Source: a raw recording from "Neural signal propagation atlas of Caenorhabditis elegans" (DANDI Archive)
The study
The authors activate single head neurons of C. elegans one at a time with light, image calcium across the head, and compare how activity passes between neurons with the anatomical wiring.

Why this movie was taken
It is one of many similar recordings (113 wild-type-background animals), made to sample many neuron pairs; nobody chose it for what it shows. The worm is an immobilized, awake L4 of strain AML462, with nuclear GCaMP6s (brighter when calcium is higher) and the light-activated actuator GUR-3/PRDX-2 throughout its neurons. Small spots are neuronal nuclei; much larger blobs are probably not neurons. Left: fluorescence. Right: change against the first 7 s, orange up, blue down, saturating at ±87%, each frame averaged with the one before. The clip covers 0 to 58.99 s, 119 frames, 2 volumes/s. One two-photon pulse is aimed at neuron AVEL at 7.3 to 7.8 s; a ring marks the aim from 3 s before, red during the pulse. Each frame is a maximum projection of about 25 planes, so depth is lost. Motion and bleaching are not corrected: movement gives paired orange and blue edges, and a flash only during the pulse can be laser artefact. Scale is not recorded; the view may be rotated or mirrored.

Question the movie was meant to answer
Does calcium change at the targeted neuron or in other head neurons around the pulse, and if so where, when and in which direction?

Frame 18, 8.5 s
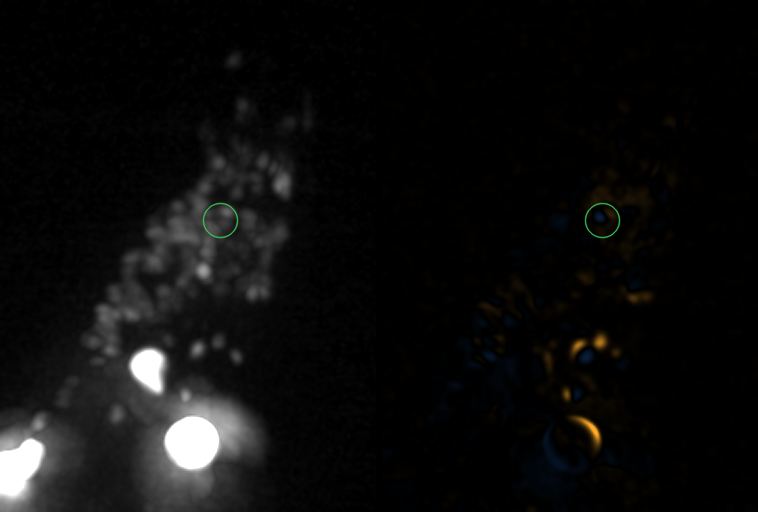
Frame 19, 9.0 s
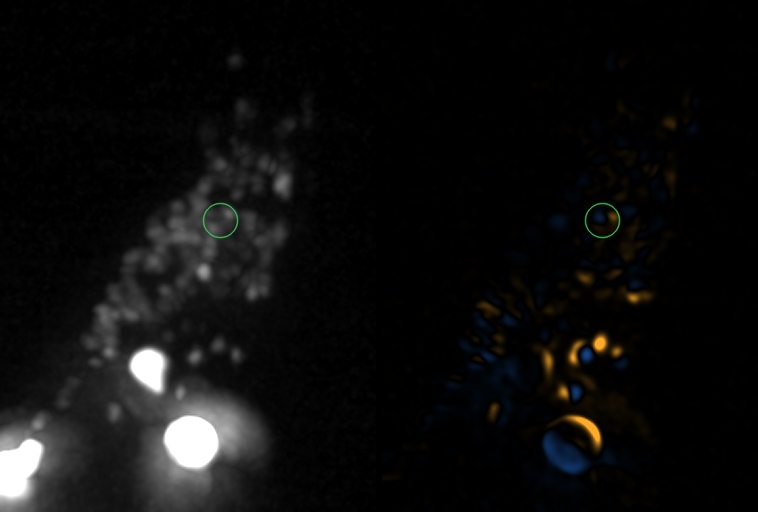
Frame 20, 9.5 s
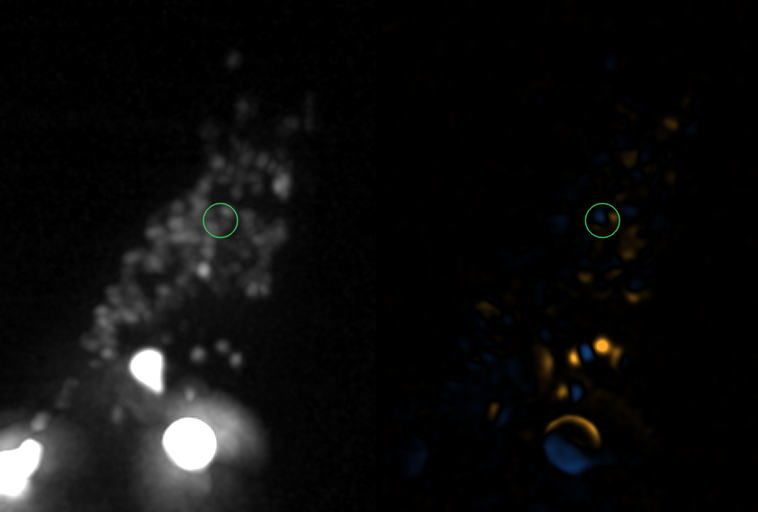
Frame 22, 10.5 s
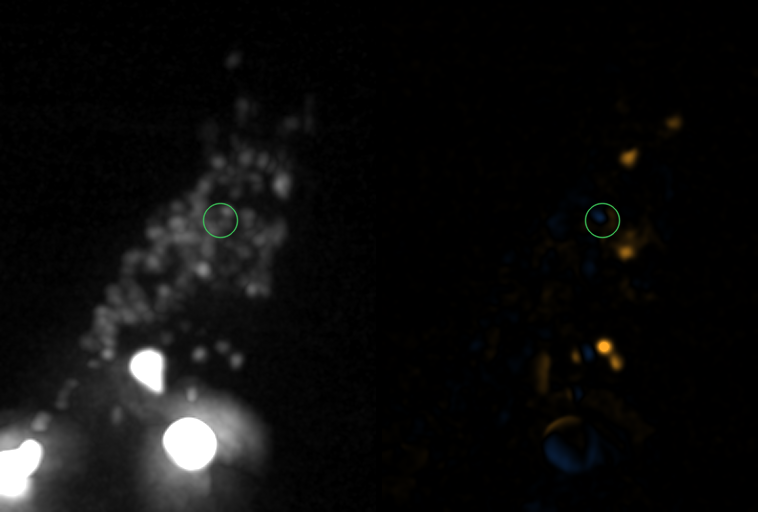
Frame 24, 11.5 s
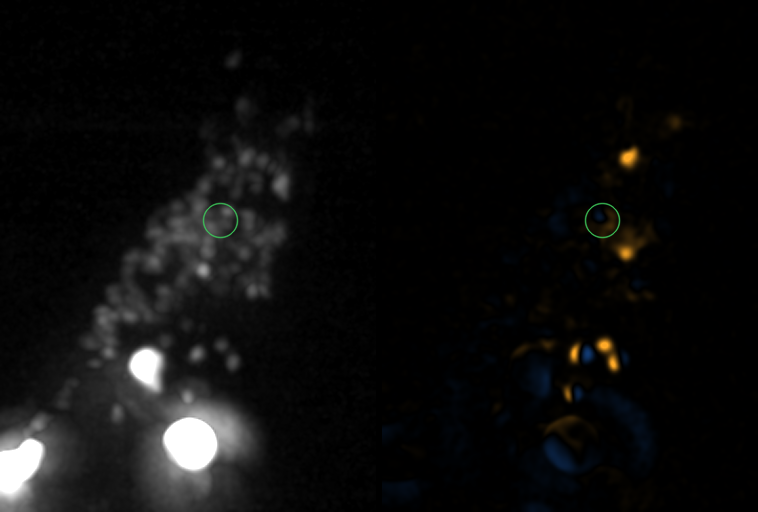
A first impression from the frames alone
A nearly invisible posterior neuron jumps several-fold within about 1.5 s of pulse onset and decays in place. Seen: a third spot appears between two visible sparse nuclei at 8.5 s, peaks near 9.5 s at about seven times its starting level, persists through the tissue recoil and fades to baseline by 24 s. Known: a fast rise and slow smooth fall suit GCaMP6s in a cell with low resting calcium. Inference: it is the fastest strong response outside the aim, although the cell lies far from it and nearer neurons respond more slowly. That distance makes stray light at the aim a weaker explanation than for neighbours, but light along the beam path and spontaneous firing remain possible.

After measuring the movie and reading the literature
Dim rear-head neuron flares after a distant pulse
In one worm, once, a nearly invisible cell far behind the laser's aim brightened about seven-fold within roughly a second of the pulse and faded over some ten seconds; which cell it is and what drove it are untested.

One cell, after one pulse, in one worm. Identity, depth and repetition after other AVE pulses could not be tested, so the cause is open.

The flare itself is real in the pixels. The nucleus is faintly visible in place from the first frame. Its signal is flat before the pulse (4.63 ± 0.23), is 6.3 in the volume at 8.0 s, 19.9 at 8.5 s and 24.8 by 9.0-9.5 s, then decays with a 4.4 s constant to near baseline by 24 s. Motion-tolerant brightness rises 7.7-fold. It is the only one of 69 spots to pass a fast-jump test; none of 477 spots in five other movies does. A weaker anterior spot rises equally early, so it is the fastest strong response, not the only fast one.

Could processing have made it? I measured the left panel, which has no frame averaging. The maximum projection hides depth, so a nucleus moving towards focus could brighten, and neighbour A's dips to 0.77-0.85 suggest some depth movement. But the cell stays bright while neighbours settle, and smaller movements at 5 and 36 s give no flare. A smooth 4.4 s decay is what GCaMP6s is known to give. The laser flash there is 0.4 counts. The clip's length limits only the spontaneous rate.

Three of four tracked sparse neighbours jerk at 8.5-9.0 s, by up to 13 px. This resembles the M1-evoked pharyngeal contraction that the source paper describes in a video caption, and M1's soma and forward axon and light response fit. Against it, the fourth neighbour hardly moves, two of five ganglion nuclei move more than 4 px, and another worm moves after its pulse without such a flare. I therefore hold a pharyngeal neuron as slightly more likely than not (55%) and M1 at 35%.

How it was driven is untested. The nuclei at the aim show no fast lasting rise; one at the ring edge rises slowly by 1.7-fold. A chain from AVEL is thus not demonstrated. A pharyngeal process inside the beam would make distance a poor argument against light, contrary to the first reader; the authors' restricted spot argues the other way. RIP is the only neural link to the pharynx. Coincidence stays at 20%: a lower-threshold rise occurs before a pulse in another movie.

Nearest paper opened: PMC10632145. What is left as new is this single trial. Deciding checks: NeuroPAL identity, the stack at 8.0-9.0 s, and this cell's record through the other pulses.

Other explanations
1. Focus or stack-edge artefact, about 4%. Against: visible in place beforehand; still about x2.5 at 13.5-14 s with neighbours within 1-3 px of home; displacements of 1.8 px at 5.0 s and 2.7 px at 36 s give box values of 4.5 and 5.2, no flare. For: the largest jerk coincides with the rise; those control movements are smaller than the 5-8 px jerk; neighbour A's flux dips to 0.77-0.85 in some frames, so some depth movement is likely; after 24.5 s the box value correlates weakly with displacement (r = 0.33; 0.04 before the pulse).
2. Laser light artefact, under 1%. Flash at the spot is 0.4 counts and the signal lasts >10 s.
3. Network drive from AVEL or other neurons, about 30%. For: timing; the pharynx is joined to the rest through RIP. Against: no clear early response at the aim, no earlier strong intermediate; an intermediate with little GCaMP change would be missed.
4. Coincidental spontaneous or pump-linked firing, about 20%. Against: no other jump of this size in 59 s of this movie or in five movies. For: one event, one pulse; records are short; at a lower threshold, rises of x1.6-1.8 occur in other movies at times not tied closely to a pulse, for example 41.0 s in rec_16073440, before its 42.9 s pulse.
5. Mechanical feedback from the jerk, about 10%. Against: small rise at 8.0 s before visible displacement, but on one frame.
6. Identity rival: a ventral-cord, retrovesicular or other posterior neuron recruited by AVE for reversal. Against: the likely cord is a separate chain at lower left. Not excluded.

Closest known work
Nearest: PMC10632145 (opened, passages). Same dataset; direct M1 stimulation contracts the pharynx and shifts neighbouring nuclei. Differs: the aim here is AVEL and a distant, unidentified cell flares. Left as new: only this single trial.
PMC8331187 (opened, passages): light raises M1 soma calcium, mainly through LITE-1, with a smaller GUR-3 part and I2/I4 input; M1 drives spitting. Differs: light over the animal, not a focused pulse elsewhere.
PMC3815062 (opened, passages): M1 soma and axon anatomy; no activity.
PMC8989417 (opened, passages): RIP is the only neural link to the pharynx; no activity.
PMC11228852 (opened, passages): the strain; light delivered to the soma suffices; my keyword passages showed nothing on activation through processes.
PMC4546535 (tried, not open): spitting circuits, not read.
PMC13014349 (not opened, abstract opening only): off-target two-photon stimulation as a known general problem.

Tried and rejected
Block cross-correlation showed almost no motion because stationary bright structure dominates; replaced by single-nucleus template tracking, where ganglion track g4 jumps to a wrong nucleus after 40 s.
The floating tracker for the cell sometimes caught neighbour A (for example 5.0 and 22.5 s); those frames were excluded and the fixed box preferred.
Flux of T was unusable on the bright halo.
Detector hits at 35-35.5 s in rec_16073384 are the drawn ring appearing; the lower-threshold hit at 4.0 s in rec_16073320 falls about when its ring appears and is probably the same (not viewed).
Whole-frame motion in other movies did not separate pharyngeal from body movement.
The detector was validated only on the target event itself; its sensitivity to very dim cells in the other movies is unknown.

